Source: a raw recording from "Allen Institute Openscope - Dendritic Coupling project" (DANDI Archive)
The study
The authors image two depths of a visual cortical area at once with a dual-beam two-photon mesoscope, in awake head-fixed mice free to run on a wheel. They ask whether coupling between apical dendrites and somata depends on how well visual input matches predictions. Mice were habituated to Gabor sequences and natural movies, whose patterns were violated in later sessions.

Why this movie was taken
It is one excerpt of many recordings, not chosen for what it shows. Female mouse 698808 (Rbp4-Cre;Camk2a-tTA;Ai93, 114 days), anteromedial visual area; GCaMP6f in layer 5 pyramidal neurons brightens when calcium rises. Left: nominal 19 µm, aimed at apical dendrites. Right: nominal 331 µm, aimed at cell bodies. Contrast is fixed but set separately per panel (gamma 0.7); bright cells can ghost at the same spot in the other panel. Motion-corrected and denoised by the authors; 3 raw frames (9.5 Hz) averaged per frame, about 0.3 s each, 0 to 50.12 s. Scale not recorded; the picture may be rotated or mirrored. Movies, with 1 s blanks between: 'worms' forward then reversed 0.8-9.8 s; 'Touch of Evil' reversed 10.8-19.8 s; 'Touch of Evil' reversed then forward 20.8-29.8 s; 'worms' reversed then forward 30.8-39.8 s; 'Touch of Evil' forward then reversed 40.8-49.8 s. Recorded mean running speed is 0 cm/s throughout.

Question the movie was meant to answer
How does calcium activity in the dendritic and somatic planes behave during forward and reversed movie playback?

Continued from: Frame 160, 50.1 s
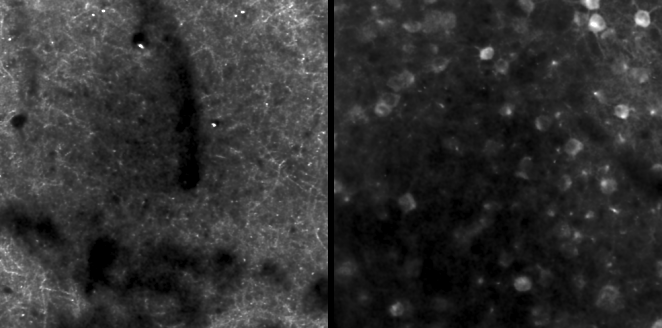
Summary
Layer 5 pyramidal neurons take input on apical tufts near the brain surface and around deeper somata. From other work, back-propagating and dendritic spikes link the two. GCaMP6f reports the calcium these spikes admit, so one cell can brighten in both planes.

Strong firing was sparse, but it rode on field-wide rises in diffuse signal, up to about 10% in the tuft plane and 15% in the deep plane, at 2.2–5, 16.4–19.5 and 36.6–39.4 s. Tuft branches fired at 2.2 and 34.0 s without a clear somatic match; at 6.3 s branches and an edge soma rose together. A star-shaped tuft and a compact deep spot, probably its trunk, fired together at 12.0 and 13.6 s. Single somata brightened near 3.8, 14.8, 16.7, 28.4, 43.5 and 49.5 s, mostly without tuft partners. The main episode came late in "worms": widely spaced tuft branches and one soma surged together at 36.6–37.5 s, fell, and rose together again at 38.8 s; the soma then cleared from about 40 to 46 s. A second tuft rose and fell twice with another compact deep spot (37.8–40.0 s), and at 40.0 s a forked branch fired with the edge soma of 6.3 s.

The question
The movie answers partly. It describes activity in both planes but cannot attribute it to playback direction. No consistent population response appeared at clip onsets, offsets or expected switches (about 5.3, 25.3, 35.3 and 45.3 s, assuming equal halves). The diffuse signal fell after two clips ended (29.8 and 39.8 s), but much less after the others and not consistently in other recordings of the dataset. The rise at 16.4 s began within a clip that had no switch. Tufts and somata were active during both directions, often separately. Joint activity was clearest at 36.6–39.4 s, in the probable forward half of "worms". The same soma showed no comparable surge during the first forward "worms" (0.8–5.3 s), so forward content alone did not reliably drive it. Each sequence ran once, unconnected processes leave cell identity uncertain, and frames of about 0.3 s, denoised over roughly 3 s on either side, cannot establish whether tuft or soma led.

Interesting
1. The first tuft and its candidate soma probably belong to one neuron that burst twice. The saturated soma hides its second rise, but its ghost in the tuft plane dropped by about 40% after 37.5 s and rose again with the tuft and the basal dendrites at 38.8 s, about a frame later. In V1, nearly all layer 5 tuft events also appear in the soma (PMC6974354), which fits. I am fairly confident. Tracing the trunk in a z-stack, then fast imaging without saturation, would test it.

2. Two tufts rose twice with compact deep spots (12.0 and 13.6 s; 38.1 and 39.1–39.4 s). They probably belong to deeper neurons whose bursts engage trunk and tuft. I am fairly confident, because timing repeats and the shapes differ. One spot also rose alone at 31.2 s, as expected if weaker events fade before the tuft. Tracing each spot to its soma would test this.

3. The field-wide rises occurred in a stationary mouse and coincided with much of the strong firing. Swings of similar size occur in other recordings of the dataset, including one with Gabor patches in another mouse, so they are probably not tied to reversal. A brief arousal change or shared feedback might raise excitability; an optical contribution is also possible. I am unsure. Pupil recordings, repeated clips, and manipulating noradrenergic or feedback axons would separate these.

